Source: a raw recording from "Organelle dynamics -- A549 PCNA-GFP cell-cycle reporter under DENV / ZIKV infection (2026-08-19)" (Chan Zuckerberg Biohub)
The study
A549 human lung adenocarcinoma cells with endogenously tagged PCNA-GFP, a reporter of DNA replication foci in S phase, were left uninfected or infected with dengue or Zika virus at MOI 5 (70,000 cells seeded per well) and filmed live in 3D on the mantis label-free and light-sheet microscope. There are 25 fields per condition, one well each.

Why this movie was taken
It is one of the 25 dengue fields in a collection made to follow this cell-cycle marker with and without infection; it was not chosen for what it shows and may be uneventful. Left: PCNA-GFP fluorescence (white). Right: label-free phase of the same field, one plane. 67 frames, 30 min apart, 5 h to 38 h after infection; 0.227 µm per pixel. No channel reports which cells are infected. Fluorescence is a projection that may not span the cells' whole depth, reduced in size, with gamma 0.55 and fixed contrast; the brightest parts can saturate. Bleaching, drift and focus are uncorrected. Fields of one well can overlap, so they are not independent replicates.

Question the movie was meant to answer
Do the PCNA-GFP signal, its pattern in the nuclei, and the cells' shape, division or survival change over this period in a dengue-infected culture, and if so, when and in which cells?

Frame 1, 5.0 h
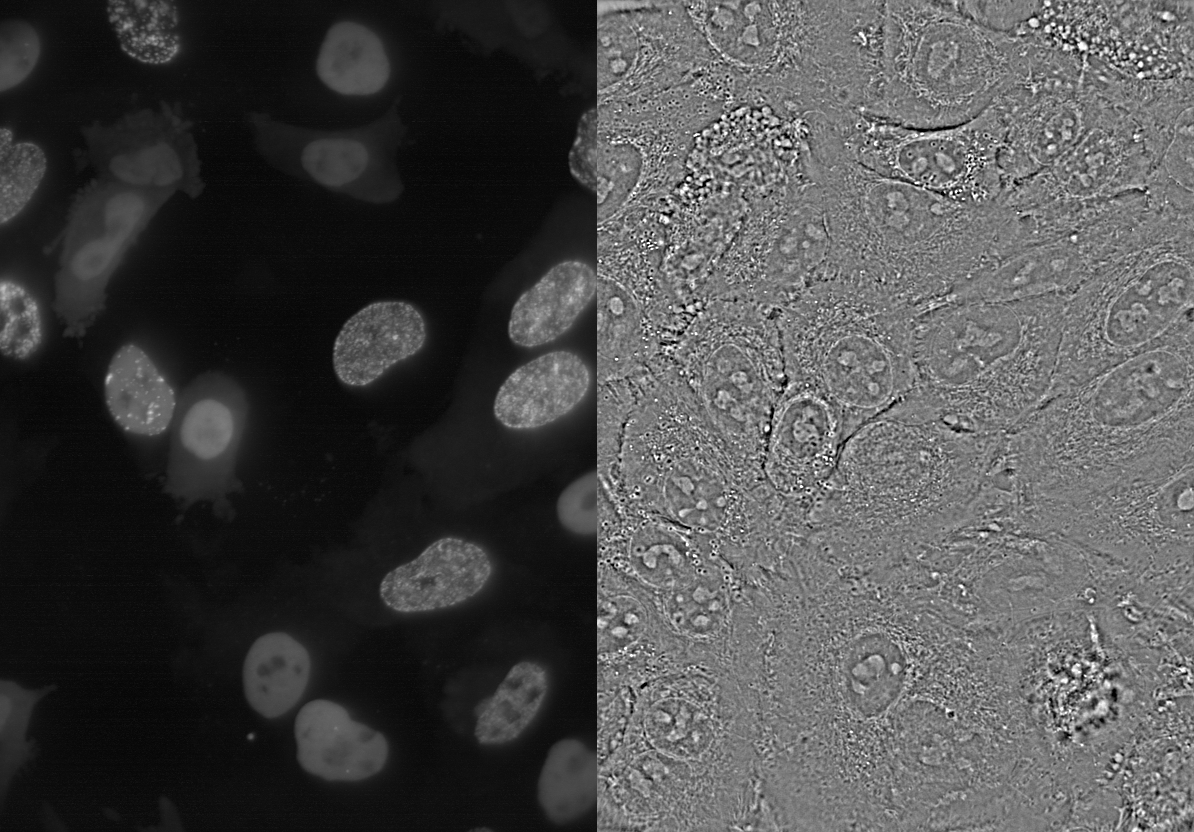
The A549 cells are cycling out of step with one another, and PCNA-GFP reports where each one is. PCNA is a ring-shaped clamp loaded onto DNA at replication forks, where it tethers polymerases. It gathers into foci in S phase and spreads through the nucleoplasm in G1 and G2, which this marker alone cannot separate in a single frame.

Roughly half the nuclei are replicating. Several, including the central ones, carry dense fine puncta typical of early to mid S. One left of centre has fewer, coarser spots, as expected later in S when heterochromatin is copied. Others are smooth, with nucleoli excluded as dark holes. A few cells also hold PCNA-GFP throughout the cytoplasm, outlining ragged edges; they could be recently divided, stressed or differently expressing cells.

Phase shows a mostly spread, attached layer with prominent nucleoli. Some cells are packed with granules or vacuoles. One compact granular mass toward the lower right lies over a dim, GFP-positive cell body, so it is probably a rounded, loosely attached cell; whether it is dying cannot be told yet. I see no clear mitosis.

Dengue replicates its RNA on ER membranes, so any effect on the cell cycle would be indirect. At 5 h infection is probably still early, and nothing here identifies infected cells. This frame is the baseline for later changes in S phase, division and survival.

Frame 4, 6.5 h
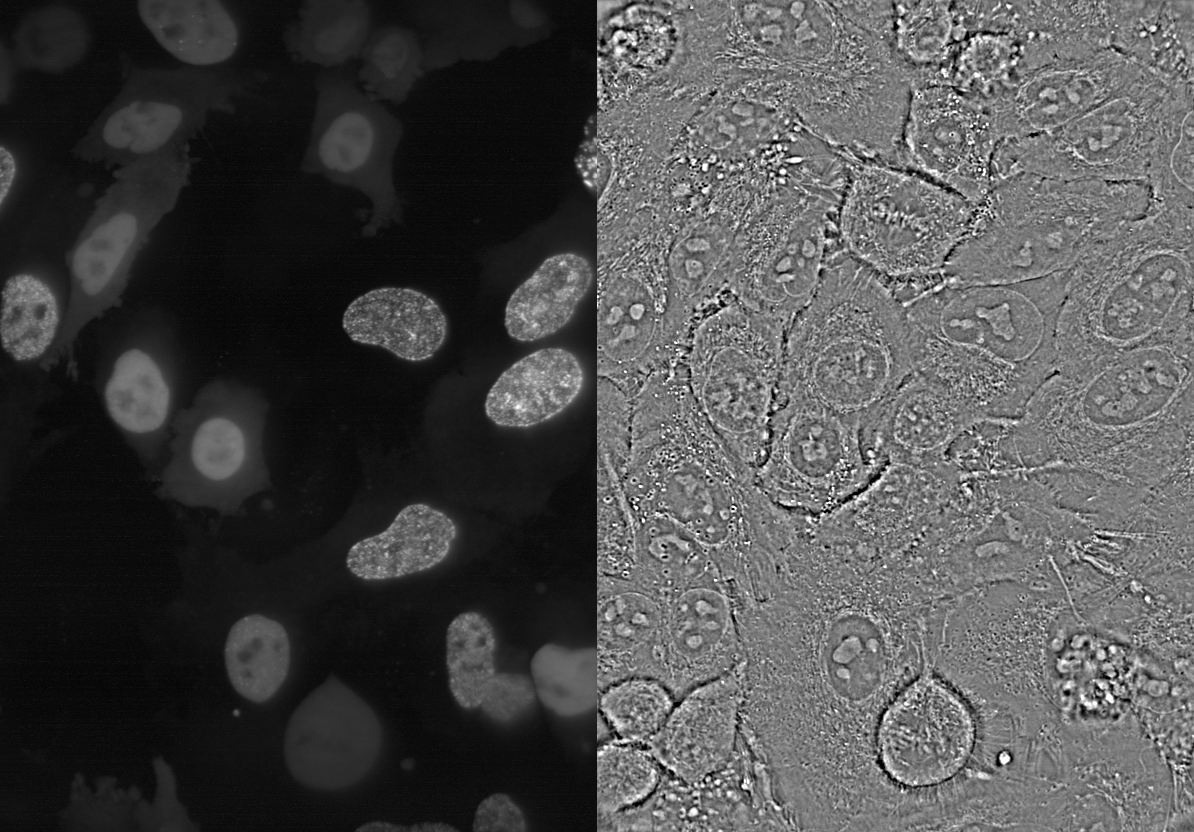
The culture is cycling actively, with S-phase exit and mitosis both under way. Left of centre, the nucleus with coarse PCNA-GFP spots becomes smooth by 5.5 h. The punctate nucleus at the top loses foci over about 1.5 h until few remain. Both fit clamps unloading as the last forks finish, which supports the late-S reading. The paired nuclei to the right brighten and their foci sharpen, so they are still copying DNA.

A smooth-nucleus cell at the top rounds up by 5.5 h, its PCNA-GFP dimming and spreading through the cell as the envelope opens, and has two small daughters by 6.5 h. A lower cell now shows the same rounding and dispersal, so both had probably been in G2. Phase shows two further divisions and a cell with aligned chromosomes, all with little visible GFP.

My "half the nuclei" estimate therefore covers only visibly GFP-positive cells. Nothing suggests dengue has blocked the cycle in these cells, though their infection status is unknown.

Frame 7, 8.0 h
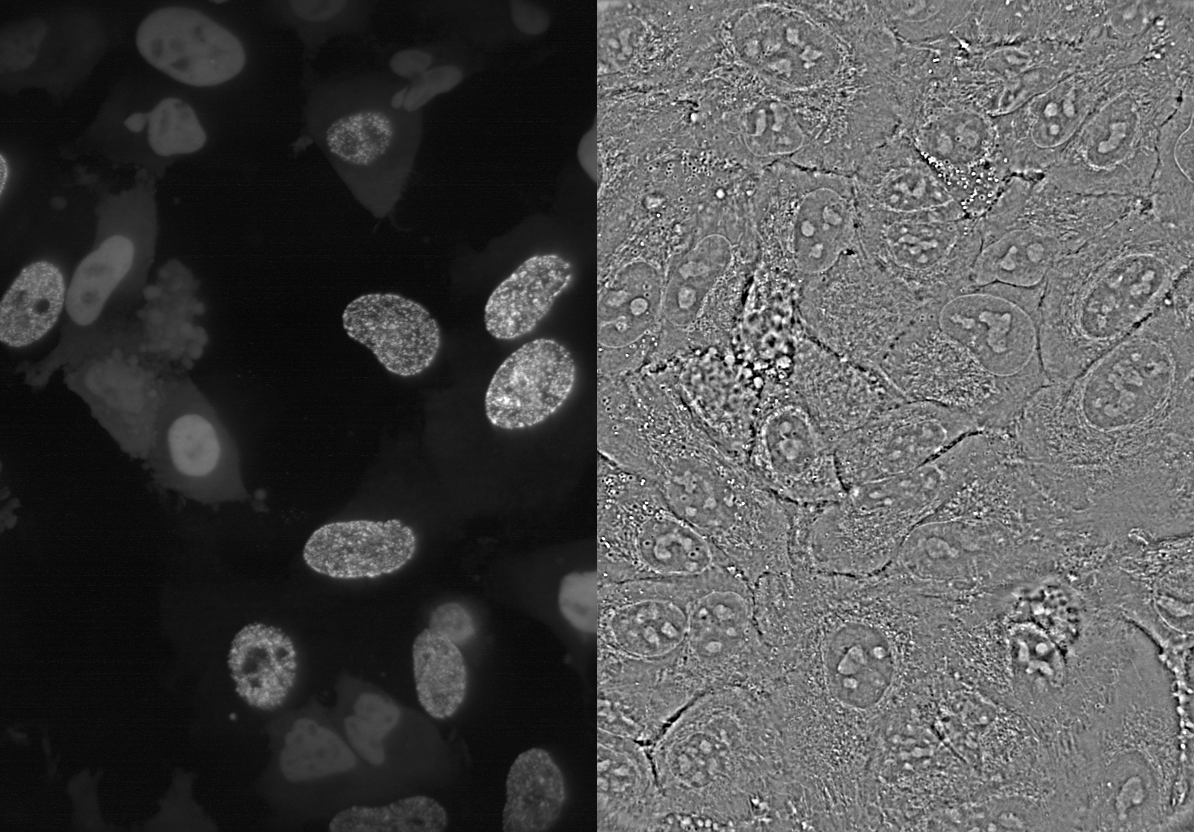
The culture is still cycling, now with S-phase entry as well as exit. Below centre, a smooth nucleus assembles PCNA-GFP foci by 7.0 h and they strengthen by 8.0 h. A nucleus near the top does the same between 7.5 and 8.0 h. Both were therefore probably in G1, with clamps now loading as origins fire. The top cell also has cytoplasmic PCNA-GFP, so that feature need not mean a failing cell. The large nucleus at the top loses its last spots, completing S, while the central and paired right nuclei keep replicating.

The lower rounded cell divides by 7.0 h; its daughters flatten and regain nuclear PCNA-GFP by 8.0 h. The metaphase cell seen in phase also yields two nuclei. Left of centre, another cell rounds at 7.0 h, then becomes two blebbing masses without clear nuclei. These could be strongly blebbing daughters or a mitosis ending in death; their recovery or collapse will decide. Nothing links this to dengue.

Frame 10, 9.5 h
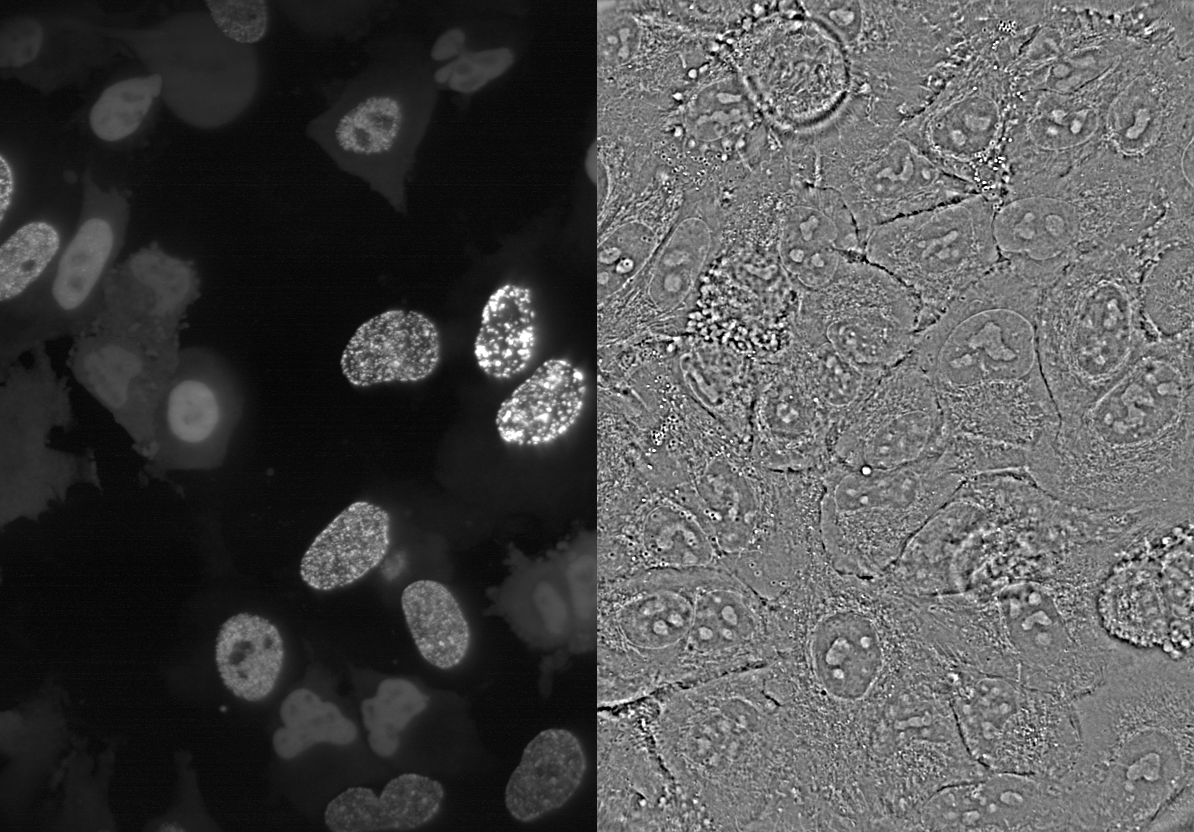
The culture keeps moving through S phase, G2 and mitosis. In the paired right nuclei, fine PCNA-GFP foci become larger, brighter and fewer, most sharply from 9.0 to 9.5 h. This fits a shift from early toward mid or late S, as replication concentrates in clustered, later-firing domains. Their matching timing suggests sister cells. The central nucleus keeps finer foci, so it is on a different schedule. The lower-right nucleus, faintly speckled since 5.0 h, becomes more clearly so; it is probably moving through S rather than entering it.

The large nucleus at the top, which had lost its last spots by 8.0 h, rounds up by 9.5 h and disperses its PCNA-GFP. Its G2 therefore lasted roughly two hours, with no sign of arrest. At the right edge, another smooth-nucleus cell rounds at 8.5 h and holds two re-forming nuclei by 9.5 h.

The two blebbing masses left of centre now look like daughters recovering from mitosis: the lower regains a nucleus and both flatten, though the upper remains granular. This argues against mitotic death. None of this points to a dengue effect.

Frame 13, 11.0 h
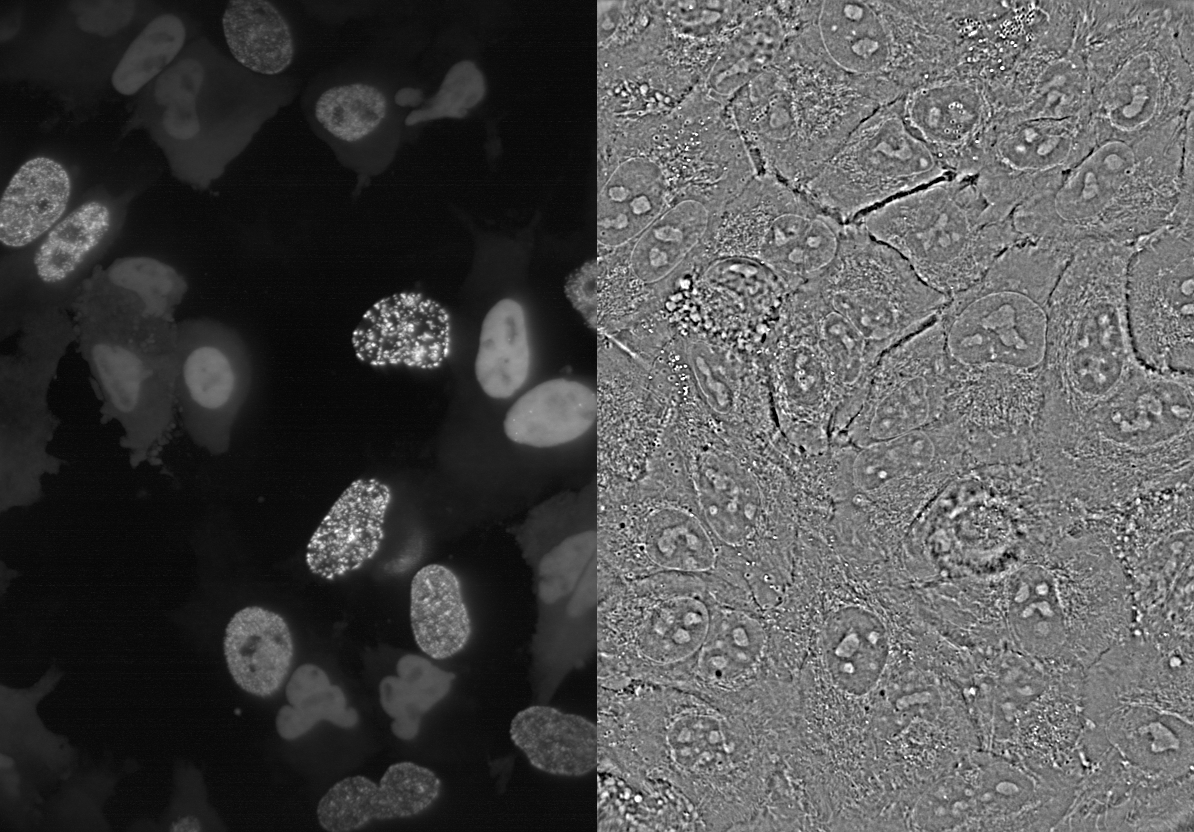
The paired right nuclei finish replicating their DNA. The upper one keeps only scattered PCNA-GFP foci at 10.0 h and a few rim spots at 10.5 h; the lower follows about half an hour behind, and both are smooth by 11.0 h. Their brighter, even nucleoplasm fits clamps unloading back into the soluble pool as the last forks terminate. The coarse pattern at 9.5 h was therefore late S, not mid S. The central nucleus and the one below it now develop fewer, brighter foci, probably following the same path a step behind.

At the left, a smooth nucleus gains foci by 10.0 h that strengthen afterwards, so S entry continues. The top mitotic cell probably divides: at 10.0 h a second faint body appears directly above the first, and both respread with dim nuclei by 11.0 h as import resumes. The lower daughter's nucleus is bent or lobed, perhaps from uneven chromosome segregation or reassembly. The right-edge daughters flatten normally.

A rounded, granular cell with dim PCNA-GFP overlies the layer below centre, perhaps dying or loosely attached. Its infection status is unknown, and the cycle shows no general arrest.

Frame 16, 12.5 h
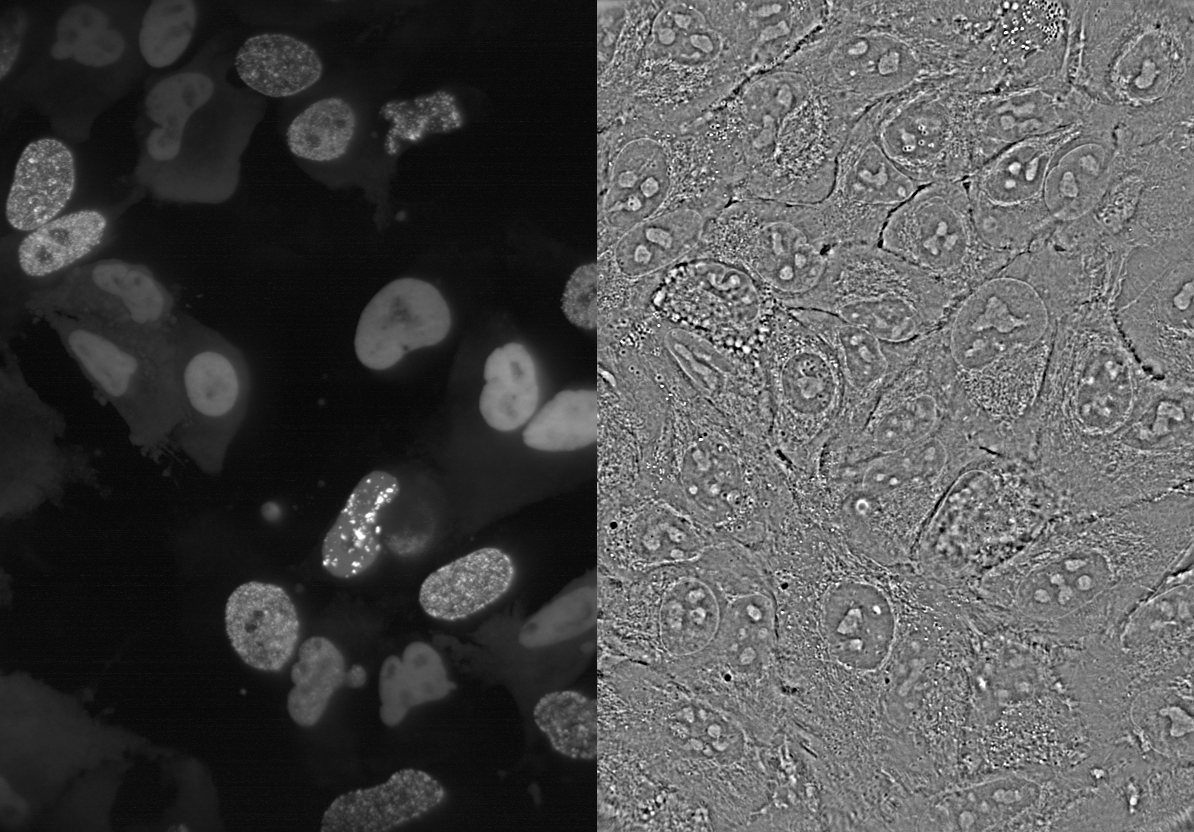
Two more cells move through the end of S phase. The central nucleus loses most of its PCNA-GFP foci by 11.5 h and is smooth by 12.0 h, while the nucleus below it coarsens, then keeps only scattered clusters at 12.5 h. As foci go, the nucleoplasm brightens, fitting release of clamps into the soluble pool and supporting the predicted sequence. The lower nucleus also bends around the dim, rounded cell beside it, perhaps because that cell presses on it. The paired right nuclei stay smooth, consistent with G2.

At the bottom, one lobed nucleus gains faint foci by 12.5 h, probably starting S, while its lobed neighbour stays smooth. A small GFP-positive body beside it could be a micronucleus or bleb. The irregular upper-right nucleus abruptly gains bright, clumpy foci between 12.0 and 12.5 h. S entry is possible, but earlier entries looked finer, so PCNA recruitment to damaged DNA is an alternative.

I see no clear new mitosis, but continued replication argues against a general S-phase block.

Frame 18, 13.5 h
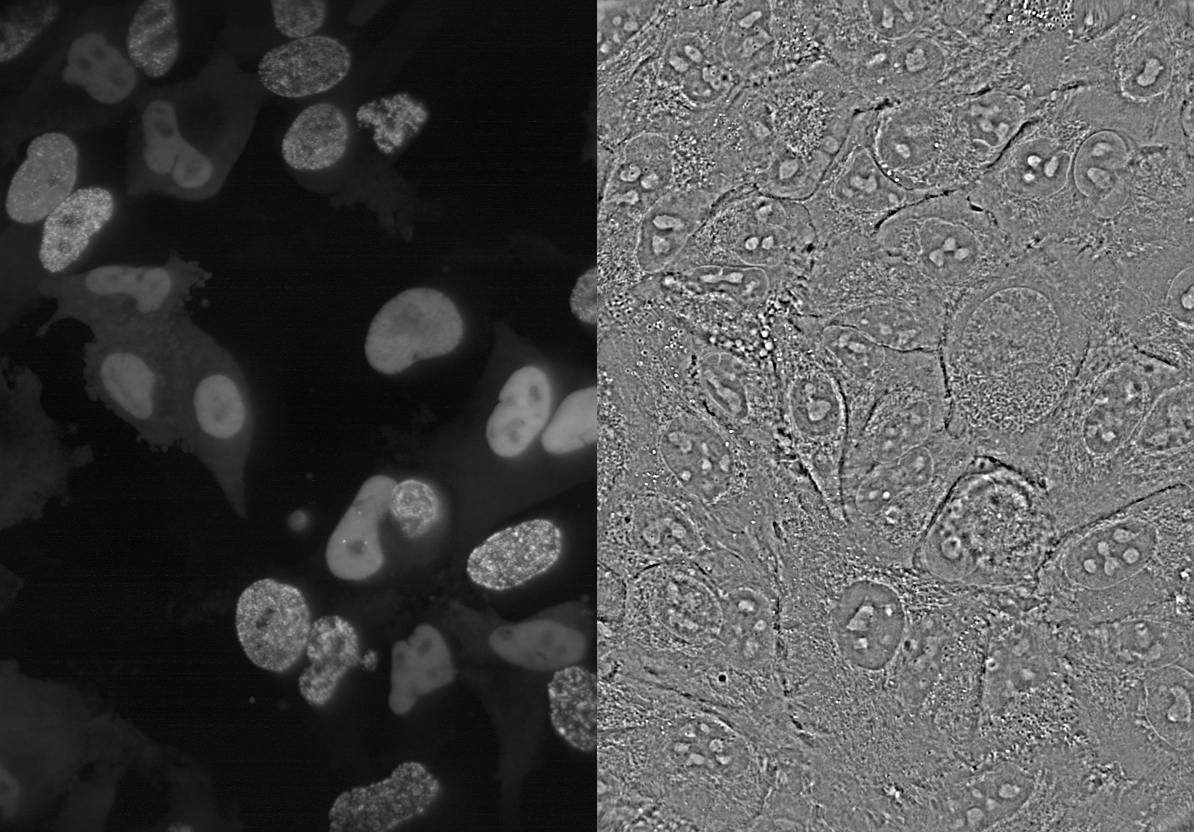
The central cell is entering mitosis. Its nucleoli fade from both phase and PCNA-GFP by 13.5 h, while the nucleus still holds its PCNA. This fits prophase before envelope breakdown, only about 1.5 h after the last foci vanished, so that smooth stage was a short G2. The paired right nuclei, smooth since 11.0 h, have not followed.

Below it, the nucleus with bright clusters completes S within half an hour: at 13.0 h only a few dots remain in a brighter nucleoplasm. The nucleus at the left edge loses most of its foci too, while one at the top gains them, entering S.

The lobed lower nucleus fills with clumpy foci, confirming S entry. Its small satellite also turns speckled, favouring a DNA-containing micronucleus. The irregular upper-right nucleus evolves similarly, which weakens the damage reading.

The rounded, granular cell now shows a compact, punctate nucleus. It may be replicating, or loading PCNA onto damaged or condensing DNA; movement into focus could contribute. Its infection status remains unknown.

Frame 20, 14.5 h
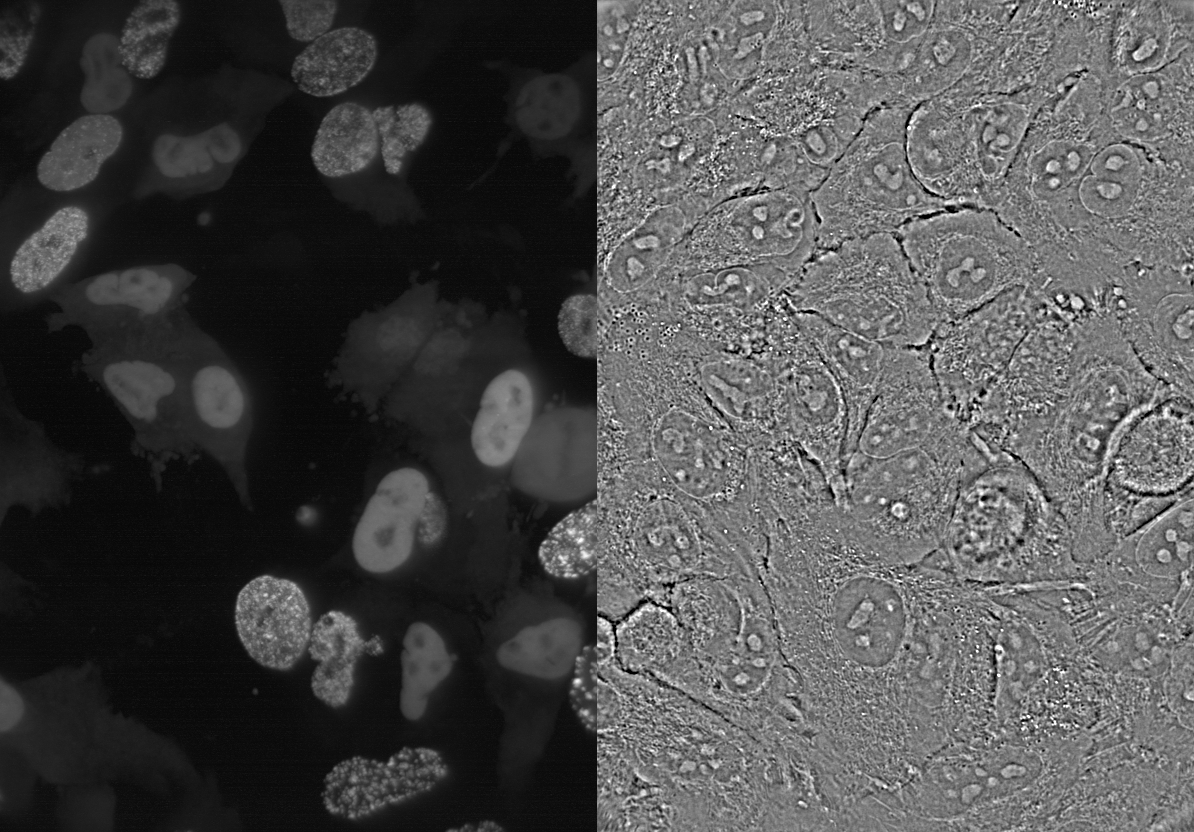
The central cell completes division within an hour of prophase. By 14.0 h it has rounded up, and its PCNA-GFP has dimmed and spread through the cell, with a dark bar where the aligned chromosomes exclude it. This fits a metaphase plate with no clamps loaded. By 14.5 h two flattened daughters lie side by side, with ragged edges, diffuse cytoplasmic PCNA-GFP and only faint nuclei, probably because nuclear import has just resumed. That supports recent division as one source of the ragged, cytoplasm-positive cells.

The lower of the paired right cells also reaches mitosis by 14.5 h, after about 3.5 h of smooth G2. Its partner stays smooth although it finished S slightly earlier, so G2 length varies even between these probable sisters.

The nucleus below centre loses its last dots, completing S, while the right-edge nucleus beneath the mitotic cell coarsens toward late S. In phase, a GFP-dim cell at lower left rounds at 14.0 h and appears to divide. The granular cell's punctate nucleus dims, perhaps partly through overlap or focus; its fate remains open. Nothing indicates a mitotic block.

